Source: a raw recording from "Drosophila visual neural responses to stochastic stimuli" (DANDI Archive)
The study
The authors altered ion channel expression in single cell types of the fly motion-detection circuit and asked how input timing affects the speed tuning of the direction-selective cells T4 (light edges) and T5 (dark edges).

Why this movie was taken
It is one of many recordings and, going by its label, a genetic control: CT1 driver with no manipulation. T4 and T5 in the optic lobe of a living female fly carry GCaMP6f (brighter when calcium rises), imaged by two-photon at 930 nm. Left: fluorescence. Right: change from baseline (dF/F against each pixel's 25th percentile in this clip), black -53.2% to white +399.0%. The session included sine-wave gratings; what was shown during this clip, and when, is not stored. The clip covers 0 to 59.69 s, only the first 780 of 12762 raw frames, 4 averaged per frame (195 frames; stated rate 13 Hz, though the series header says 3 Hz). No scale; orientation uncertain. Frames appear already motion-corrected; black margins and jumps can remain. Stripes or uniform flicker are probably stray stimulus light. It may be uneventful.

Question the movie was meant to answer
How does calcium in unmanipulated T4 and T5 cells behave during visual stimulation, where and when?

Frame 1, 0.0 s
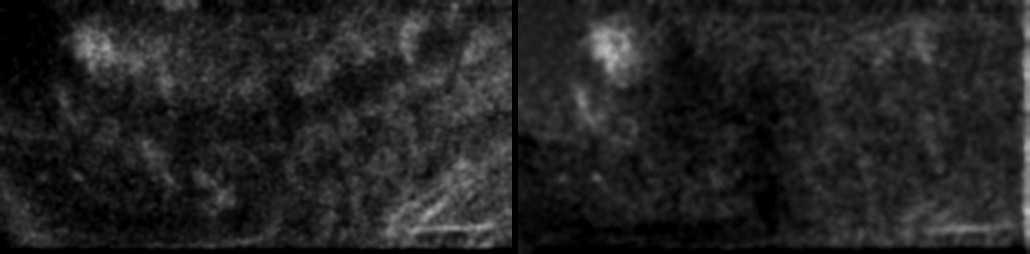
T4 and T5 are the first strongly direction-selective neurons in the fly's motion pathway. From other work, T4 dendrites in the medulla compare inputs from neighbouring points in visual space carrying light-edge signals, while T5 dendrites in the lobula do the same for dark edges. Excitation and inhibition arriving with different delays favour one direction of motion, and both types send axons to four direction-specific layers of the lobula plate. CT1, a wide-field inhibitory neuron, contacts both dendrites through largely independent local terminals. Its channels are presumably unaltered in this control, so T4 and T5 should show their normal timing. GCaMP6f reports their calcium, which lags and smooths the underlying voltage.

At the start, calcium is mostly near baseline across the labelled neuropil, with one compact region clearly above it in both raw fluorescence and dF/F, and a weaker elongated patch beside it. Those processes are probably active, either driven by a local stimulus or spontaneously, though a shift in tissue position could also raise dF/F there. The fibrous bundle at the opposite corner may be neurites, but its sharp straight streak could be a registration edge. A single frame cannot separate T4 from T5, assign lobula plate layers, or link this activity to motion.

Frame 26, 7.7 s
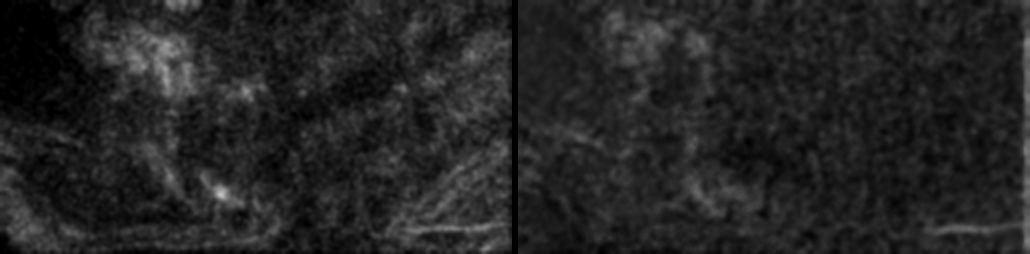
The strong focal signal seen at the start fades over about two seconds, and no comparably strong T4/T5 response replaces it. Its dF/F roughly halves by 1.2 s and is under a third of its starting value by 2.5 s. Background light in the darkest, unlabelled corner also drops over these seconds, as stray stimulus light would, so this may be the tail of a response to something shown before or at the start. The raw pattern changes too: the compact patch gives way to a broader, branched one, while the two small processes deeper in the field stay almost in place, so a small shift in plane may contribute.

From then on, the broad patch and the small processes stay modestly above baseline, while the rest of the neuropil fades toward it. This could be weak, sustained calcium in a subset of T4/T5 processes, although sheath-like outlines sharpen over the same seconds, so slow drift may add to it. The straight streak vanishes and returns at the same place, meeting the oblique fibres at one end, so it may be a thin process crossing the plane; the fibres persist and are probably neurites. No rhythm or spread points to grating motion.

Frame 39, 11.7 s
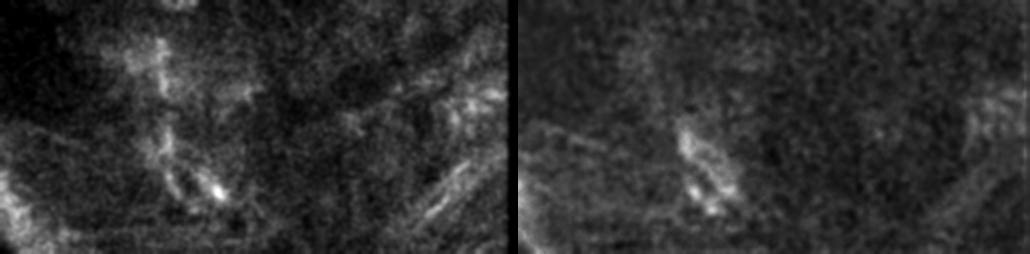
Separate groups of T4/T5 processes are now activated in turn, very probably by the visual stimulus. Faint signal emerges at about 8.9 s on the side near the oblique fibres. By 9.8 s, at least three compact clusters are well above baseline in both raw fluorescence and dF/F. One collapses by 11.1 s, while its neighbour nearer the field edge declines more slowly. As that decline continues, the paired small processes across the field, which had dropped to near baseline, rise from 11.4 s and are bright along their length at 11.7 s.

Two things point to visual drive. Background light in the darkest, unlabelled corner climbs over the same seconds, as stray light from a brightening screen would, and T4/T5 cells in other control flies become active at about the same time in their recordings. Spontaneous activity would not share that timing. The patchiness fits retinotopically local drive, or groups with different direction preferences responding in turn.

The oblique fibres change shape around 9.8 s, so slight local movement remains possible. The labelled tissue margin brightens with the paired processes, but the tissue there hardly shifts, so a shared calcium rise is more likely than displacement.

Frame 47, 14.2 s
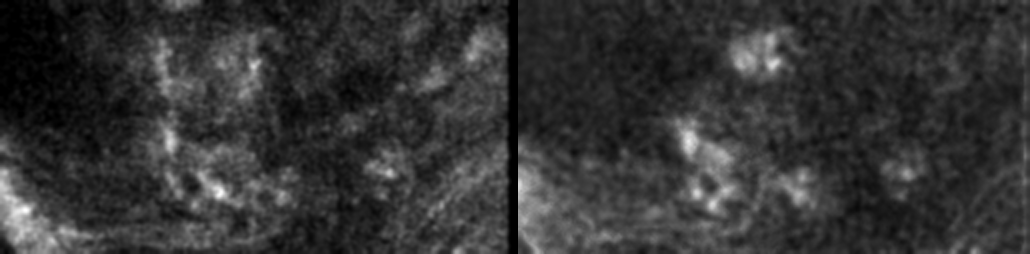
T4/T5 calcium now travels as a wave along one row of processes, from beside the paired small processes toward the oblique fibres. A cluster next to the pair is active at 12.0 s, the process beyond it at 12.3 s, a larger group nearer the fibres at 12.6 s and that group's fibre-side end at 12.9 s, so the front covers about a fifth of the field width in 0.9 s, each group fading within a few tenths of a second. T4 and T5 terminals are laid out retinotopically in the lobula plate, so an edge moving across the eye should produce such a front. In other control flies a wave runs the same way along a similar row in the same second, which makes a moving stimulus much likelier than spontaneous activity. Background light is higher than before it, so a bright edge driving T4 is a reasonable guess.

After the front passes, some processes stay on. The first cluster is active again by 13.2 s and remains so, a compact spot near the fibres flares at 13.5 to 13.8 s and fades, and another patch builds from 12.9 s across the neuropil. The paired processes hold their shape and stay elevated, arguing against a whole-field shift.

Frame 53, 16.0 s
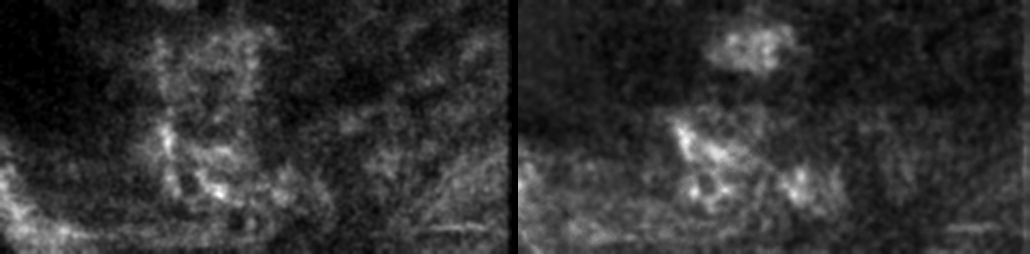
T4/T5 calcium now looks more sustained than staggered. The isolated patch broadens between 14.2 and 15.7 s, its signal extending to one side while the part already active stays above baseline. This suggests that neighbouring processes are recruited without the first ones switching off, as could happen if a stimulus kept driving adjacent inputs. Background light in the unlabelled corner stays high through these seconds, as it would if a bright screen remained in view. Raw fluorescence fills in at the patch too. The larger group across the quieter neuropil stays elevated throughout and keeps its branched, ring-like form, while the small cluster nearer the oblique fibres fades after 15.1 s and is almost lost by 16.0 s. Such opposite changes argue against a uniform brightness change.

The isolated patch seems to dim at 16.0 s, but everything in that part of the field loses about a quarter of its signal at once, along a straight boundary, because one of the four raw frames averaged there is blank. Its calcium need not have changed. Nothing repeats at a regular interval, so grating-driven responses are not established.

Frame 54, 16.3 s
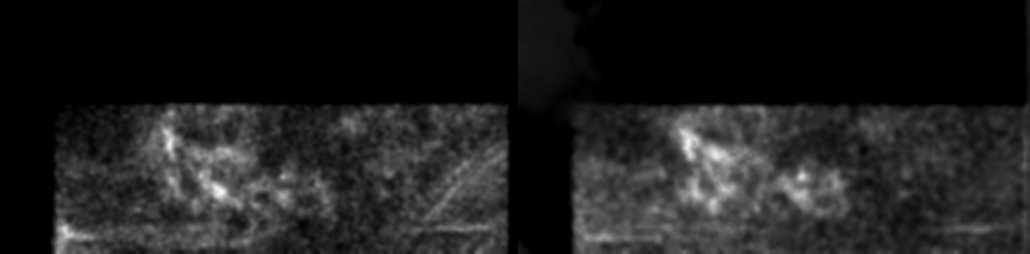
The T4/T5 group across the quieter neuropil remains active through what is probably a registration error, with no real movement of the brain. Its two brightest processes keep their positions relative to each other and stay well above baseline in both raw fluorescence and dF/F, and the neighbouring cluster toward the oblique fibres also stays elevated. This persistence fits continuing calcium, or GCaMP6f signal that has not yet decayed over about 0.3 s. It does not show fresh drive.

The isolated patch has left the usable field because the stored image was misplaced and part of it lost, so its absence says nothing about calcium. The tissue that remains in view matches the frame before about as closely as neighbouring frames match each other, and lies within about a pixel of it. A brain displaced that far would hardly keep the same processes in the same plane. The same fault, mixed into the average, accounts for the patch's apparent dimming at 16.0 s.

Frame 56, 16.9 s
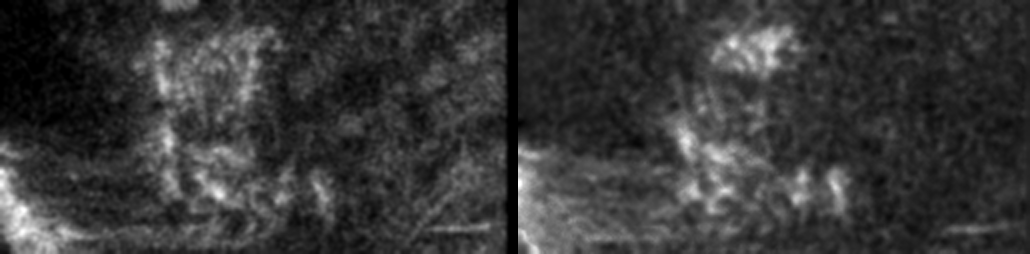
The isolated T4/T5 patch is clearly above baseline when the field returns at 16.9 s, at almost the level it had before the interruption, so its disappearance was a loss of view and its calcium probably stayed high. Its faint trace at 16.6 s is valid and blank raw frames averaged together, not a calcium onset.

Only one end of that region is active: raw fluorescence also outlines long borders of the neuropil where dF/F is low, which fits GCaMP6f at its resting level in those processes. This localised elevation fits retinotopically restricted drive.

The group across the quieter neuropil stays active at an unchanged level. Nearer the oblique fibres, one process becomes distinct by 16.6 s. Its signal had been climbing since before the interruption and continues to rise, so this is probably gradual recruitment by local input, and refocusing is not needed to explain it. The dF/F along the labelled tissue margin was already high and closely follows the active group, so it probably reflects shared calcium or scattered fluorescence more than displacement.

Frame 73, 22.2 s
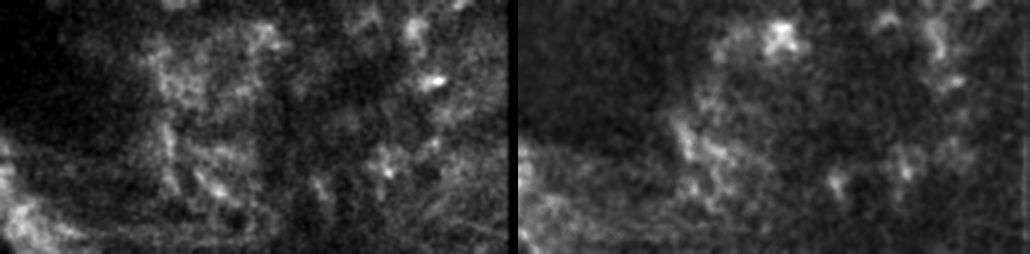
T4/T5 activity is slowly redistributed among local groups, and a new set of processes then lights up in neuropil that had been near baseline. The cluster beside the persistent group fades between about 17 and 20.6 s, while the elongated process next to it peaks near 19 s and has lost about half its signal by 22.2 s. A small cluster on the oblique-fibre side emerges at about 20.3 s and strengthens by 21.2 s. By 22.2 s, a chain of compact spots beyond it is bright in both raw fluorescence and dF/F. The cluster's gradual start favours a real calcium rise. The chain appears as background light begins to fall, when processes in another control fly also brighten, so a changing stimulus is a likely cause, though the fibres fade as it appears and a local change of plane could add to it.

The isolated patch contracts toward one end, weakens at 20.3 s, then brightens there by 21.2 s while its neighbours keep their places. This is probably renewed drive to a subset of processes, though it sets no rhythm.

The group across the quieter neuropil falls only slightly over 5 s, far outlasting GCaMP6f decay. It was equally bright before the interruption, so sustained calcium is the simplest reading.

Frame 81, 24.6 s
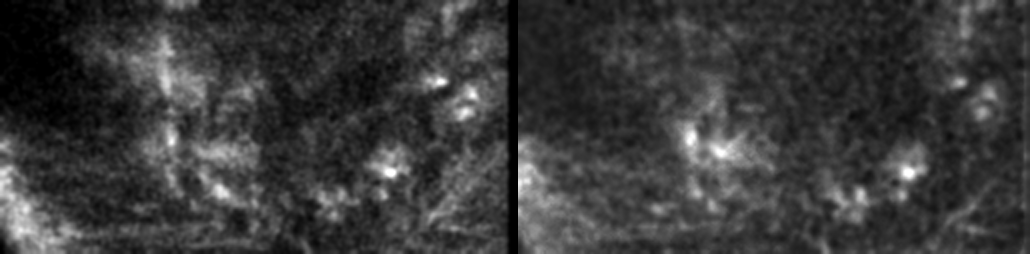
A second wave of T4/T5 calcium begins along the row of processes nearer the fibres, as activity elsewhere tapers. The group across the quieter neuropil brightens at two foci at 24.0 s, processes beside it toward the fibres rise at 24.3 s, and spots farther along the row follow at 24.6 s. This is the order seen at 12.0 to 12.9 s, and similar waves run along this row in other control flies within the same seconds, so a moving stimulus is the likely cause. Background light in the unlabelled corner is now falling, which would fit a dark edge driving T5, though the movie does not separate the two cell types.

The isolated patch, still strong at 22.2 s, declines through 23.1 and 23.7 s and is lost by 24.3 s. GCaMP6f alone clears faster than this, so drive to those processes probably tapers.

Meanwhile the cluster near the oblique fibres strengthens by 23.1 s and stays high for at least 1.5 s, which suggests sustained calcium there. The chain beyond it weakens, and new spots brighten beside it by 24.6 s. The quieter half of the tissue keeps its place, so a whole-field shift does not explain these changes.

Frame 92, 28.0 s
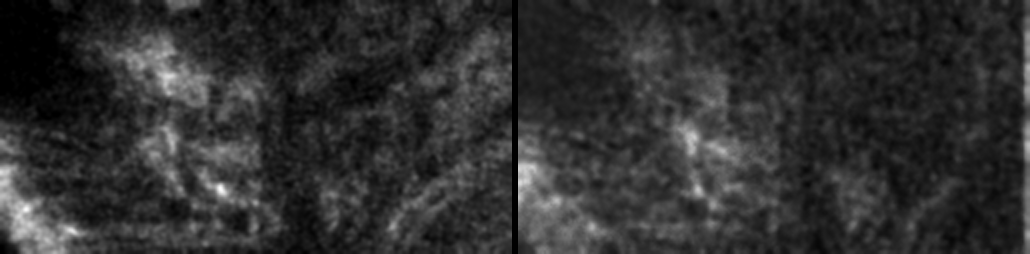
T4/T5 processes near the oblique fibres fall quiet, probably because the stimulus that drove them has passed. The wave along their row ends at 24.9 s, when the main cluster is at its brightest and a bent neurite beside the fibres is also bright. That cluster then falls to less than half by 25.2 s and is at baseline by 25.8 s, a stepwise decline that fits GCaMP6f decay after drive stops. Other control flies finish a similar wave at about the same time. Background light is falling too, but far too little to account for the change. Faint linear structures near the fibres replace the clusters, so a small local shift remains possible, but the quieter half of the tissue keeps its place and form. From 25.8 s dF/F nearby stays low, apart from a weak, diffuse rise close to the fibres at 27.4 to 28.0 s.

The group across the quieter neuropil behaves differently. It keeps its form through this, then its two foci dim gradually, most clearly by 28.0 s. Because the raw branches largely persist, waning calcium is plausible, and the pace suggests tapering drive over seconds. However, the upper branch broadens from about 27.4 s, so slow drift may contribute. Neither change shows a grating rhythm.

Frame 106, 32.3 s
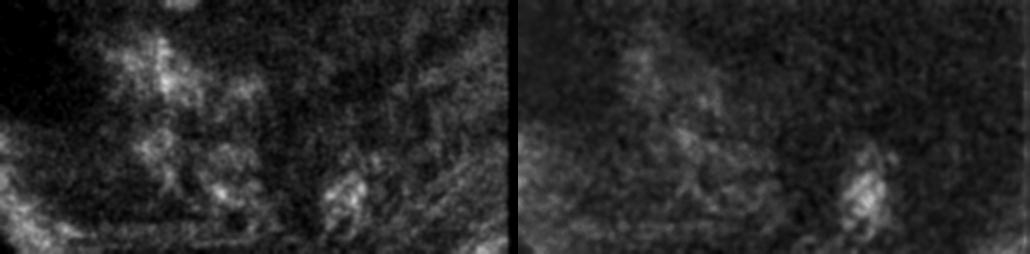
T4/T5 processes beside the oblique fibres become active again, most likely through a real calcium rise. The weak, diffuse elevation at 28.0 s, which I called too faint to count, may have been its beginning. A few spots stand out by 28.6 s, then the cluster fills in through 29.5 and 30.2 s and peaks near 30.8 s in both raw fluorescence and dF/F. It is still high at 32.3 s, with much the same lobed form and small satellite spots. Lasting longer than GCaMP6f decay, this suggests continuing or repeated local drive, visual or spontaneous. The dip at 31.7 s is too small to show a rhythm. The fibres lose their paired outline from about 30.2 s, so slow drift in plane may add to the brightness.

Meanwhile, the group across the quieter neuropil keeps dimming in dF/F, although its raw branches largely persist. Waning calcium remains plausible, but the tissue margin fades too, so drift probably contributes. The opposite changes rule out uniform stray light as the main cause.

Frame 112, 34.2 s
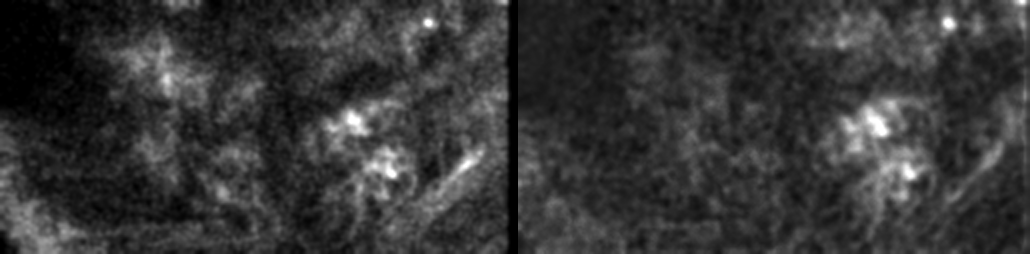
A new wave of T4/T5 calcium starts here, this time in the deeper row and running away from the fibres. The earlier cluster stays bright through 33.5 and 33.8 s even though the fibres sharpen again, which weakens my suggestion that drift in plane added to its brightness and favours sustained calcium.

A compact spot appears near the far edge at 33.5 s. By 33.8 s an elongated process beside it and another nearer the cluster are bright in both raw fluorescence and dF/F. At 34.2 s the elongated process has faded while the spot holds its place, and a large two-lobed group is strongly elevated between spot and fibres. Its deeper lobe lies farther along the deeper row than the process active at 33.8 s, so the front is advancing toward the quieter neuropil.

In other control flies a strong wave crosses a similar row in this direction at the same time, and background light is rising again. A moving edge, probably bright, is therefore the likely cause, and spontaneous activity is unlikely. The direction is opposite to the waves near 12 and 24.5 s, which ran in a neighbouring row. Fine branches replace the old cluster at 34.2 s, so slight local movement may also contribute.

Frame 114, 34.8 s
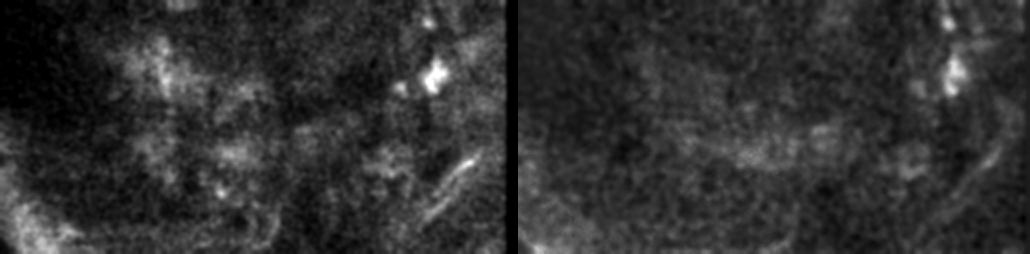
The T4/T5 calcium wave keeps advancing along the deeper row toward the quieter neuropil, each group active for only a fraction of a second. At 34.5 s the deeper lobe gives way to an adjacent patch farther along the row, and by 34.8 s that patch has faded and weaker signal has reached the central neuropil beyond it. The front keeps one direction and a fairly steady pace, as expected when a moving edge passes over the receptive fields of neighbouring columns in turn. Each group's quick fall fits GCaMP6f decay after brief drive.

Other sites respond outside the wave. The lobe nearer the oblique fibres weakens at 34.5 s but keeps its brightest spot in place, then nearly fades by 34.8 s; a separate patch near the field edge strengthens and is lost; and a compact process between the persistent edge spot and the fibres becomes strongly active at 34.8 s. These may be cells with other preferred directions or receptive fields.

The fibres and quieter neuropil stay in place, arguing against a whole-field shift. The movie fixes the direction of the wave in the tissue, but without the stimulus and the orientation of the brain it cannot give the direction of motion in the fly's visual field.

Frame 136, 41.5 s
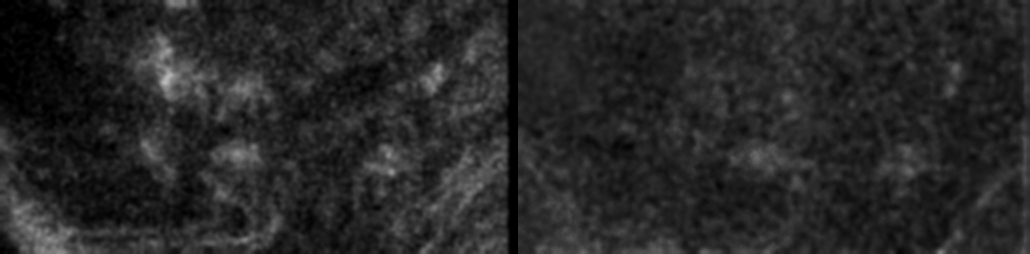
The T4/T5 wave reaches the group across the quieter neuropil, which nearly triples its dF/F by 35.1 s and then fades over about 3 s. It has crossed roughly two-fifths of the field in about 1.2 s. The slow fade outlasts an isolated GCaMP6f transient, so these processes probably keep receiving input after the front has passed, as they did after 11.7 s. The labelled margin rises and falls with them while the tissue stays put, so displacement is an unlikely cause.

A second, stronger event follows near the fibres. The compact process active at 34.8 s weakens by 36.0 s, then becomes very bright by 36.9 s as an adjacent cluster deeper in the neuropil joins it. Both saturate the display at their peak, then fade in place through 38.2 and 39.4 s. The cluster is near baseline by 40.3 s, and only a trace of the first process remains at 41.5 s. The retained outlines favour falling calcium, with tapering or repeated drive, or slow calcium clearance after strong activation. A neighbouring patch fades sooner, by 38.2 s, and returns faintly by 40.3 s, so the processes do not share one time course. Nothing recorded here shows what feature of the stimulus, if any, drove this later rise.

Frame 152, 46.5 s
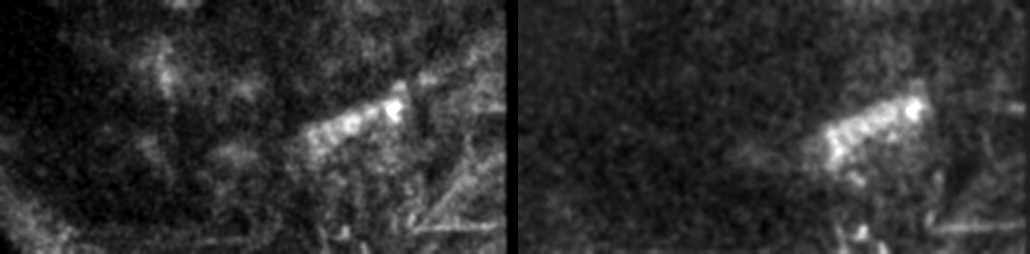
A compact group of T4/T5 processes close to the oblique fibres undergoes a gradual calcium rise, and a new wave then starts in the deeper row. The group's two foci emerge at 43.1 s, then its ring-like outline and short extension strengthen in place through 44.9 and 45.8 s, in both raw fluorescence and dF/F. A rise over more than 2 s suggests sustained or repeated input building up the GCaMP6f signal. The last trace of the process active earlier is lost by about 43 s. One spot beside the quieter neuropil is bright briefly around 44.0 s, probably a short transient.

At 46.2 s weak signal appears along the fibre-side half of the deeper row, and at 46.5 s a long, segmented band there is strongly elevated while the compact group fades. The band lies along the same row as the wave at 33.8 to 35.1 s. Its segments could be neighbouring columns active almost together. Other control flies respond in a similar row at this time, and background light is beginning to fall, so visual drive, possibly by a dark edge, is likely. The fibres sharpen and the texture near them changes, so slight local movement may help reveal the band, but it need not be the cause.

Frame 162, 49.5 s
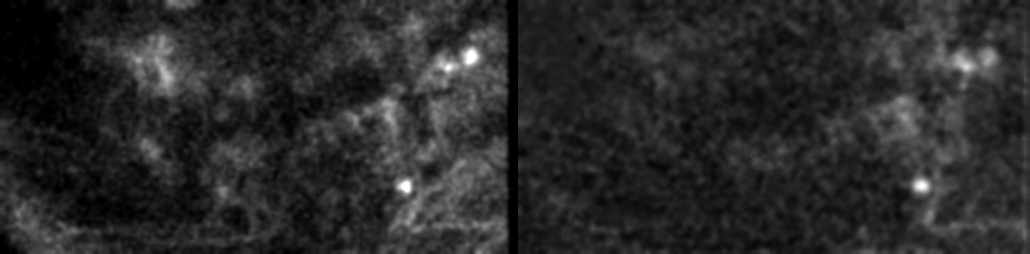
The T4/T5 band is one moment of a wave that sweeps the deeper row toward the quieter neuropil. By 46.8 s its active edge has extended inward, and at 47.1 s the strongest signal is in the cluster beyond the band's far end, where the persistent group used to be, while the middle of the band has already dropped. That cluster has halved by 47.4 s and is low by 48.0 s, as expected for a GCaMP6f transient after brief drive. The sweep follows the same row and direction as at 33.8 to 35.1 s and occurs at the same time in other control flies, so a moving stimulus is very likely. Background light is falling, so a dark edge acting through T5 is the natural guess.

The fibre-side end behaves differently. It falls partly at 47.1 to 47.4 s, strengthens again, stays high at 48.0 and 48.6 s, then declines by 49.5 s, suggesting renewed or longer input after the front has passed.

Two processes near the field edge brighten gradually, and a compact spot beside the fibres strengthens sharply at 48.6 s and peaks near 49.2 s; all outlast the cluster. The fibres change little as that spot rises, so calcium is likelier than movement.

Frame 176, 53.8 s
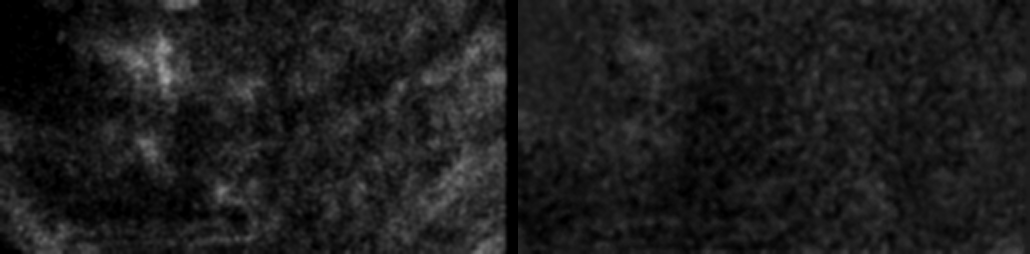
The T4/T5 processes near the oblique fibres fall quiet, and this time the decline is probably mostly real. The compact spot beside the fibres and the two processes near the field edge are all much dimmer by 50.2 s, yet traces remain at the same sites in both raw fluorescence and dF/F, and are essentially lost by 51.1 to 51.4 s. A stepwise fade in place over 1 to 2 s fits GCaMP6f decay after drive stops. The fibres change form during it, so local movement may contribute to the loss.

From 51.4 to 53.8 s no strong response appears there, even as the fibres sharpen and then blur. Modest changes of plane therefore need not create bright clusters, which strengthens the case that the earlier strong ones were calcium. Background light in the unlabelled corner is low and steady by now, and overall activity in several other control flies also sinks over these seconds, so a pause with no edge moving and the screen dim is the likeliest cause.

The quieter neuropil keeps its branched form. Its weak dF/F rise at 51.7 s comes with a brightened line along the tissue, so slight displacement is likelier than new activity.

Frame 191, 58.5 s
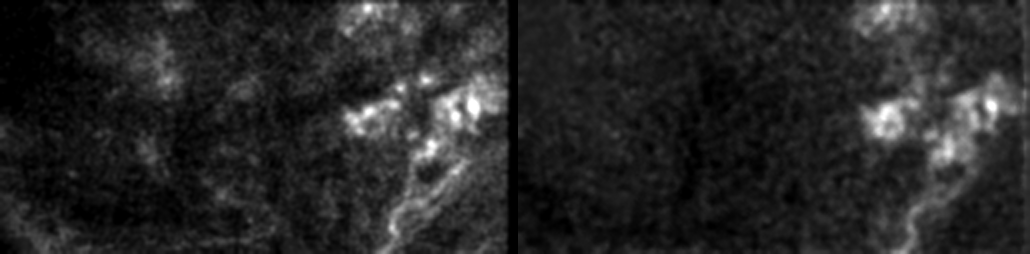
After several seconds of quiet, T4/T5 processes near the oblique fibres become strongly active, very probably through a visually driven calcium rise. A faint dF/F spot at 56.9 s marks the first cluster. By 57.2 s it is rising together with a winding neurite that runs into it, and by 57.8 s a second cluster beside it is also elevated. By 58.5 s a neighbouring cluster deeper in the neuropil has strengthened, the patch by the field edge is brighter, and a second strand has joined the neurite, while the first clusters persist. The quieter neuropil keeps its layout, arguing against a whole-field shift.

The pattern closely repeats the one at 9 to 10.5 s, with several of the same clusters active. Background light is rising again as it was then, and overall activity also rises in several other control flies. A repeat of the same stimulus about 48 s later would explain this.

A neurite brightening with its apparent terminals or dendrites would fit depolarisation opening calcium channels throughout connected processes, though a local plane change could also sharpen it. I may therefore have blamed movement too readily when the fibres changed form earlier: some of those changes could have been calcium within them.

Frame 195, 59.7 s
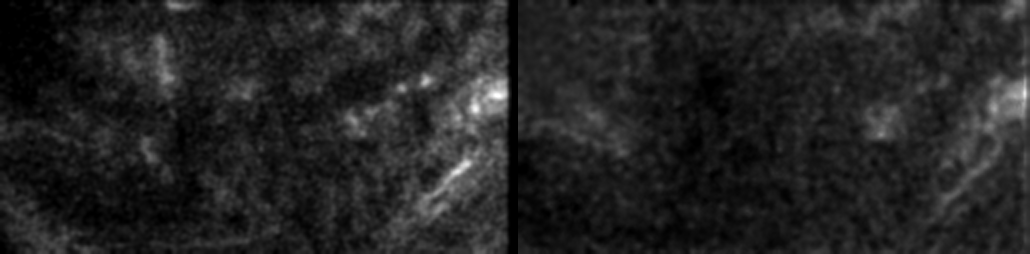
The T4/T5 activity winds down cluster by cluster, most likely as drive to each group ends and GCaMP6f signal decays. The cluster at the end of the winding neurite is still bright at 58.8 s, much weaker by 59.1 s and almost gone by 59.7 s. The deeper cluster and the patch by the field edge fade over about a second, the former leaving a trace in place. The cluster with the brightest spot, nearest the field edge, is the last to peak, at about 59.1 s; it holds until 59.4 s, then falls.

The neurite's strands fade unequally too: the branch to the first cluster dims with it, while the strand looping into the longest-lasting cluster stays elevated. This strengthens the idea that calcium is shared along connected processes, though the fibres also straighten, so slight movement may contribute. The staggered peaks and endings fit a stimulus reaching different receptive fields at different times, but they do not line up along one row, so no wave direction can be read here.

At 59.7 s a weak dF/F rise appears in the quieter neuropil along a faint tissue line, more likely displacement than a response.

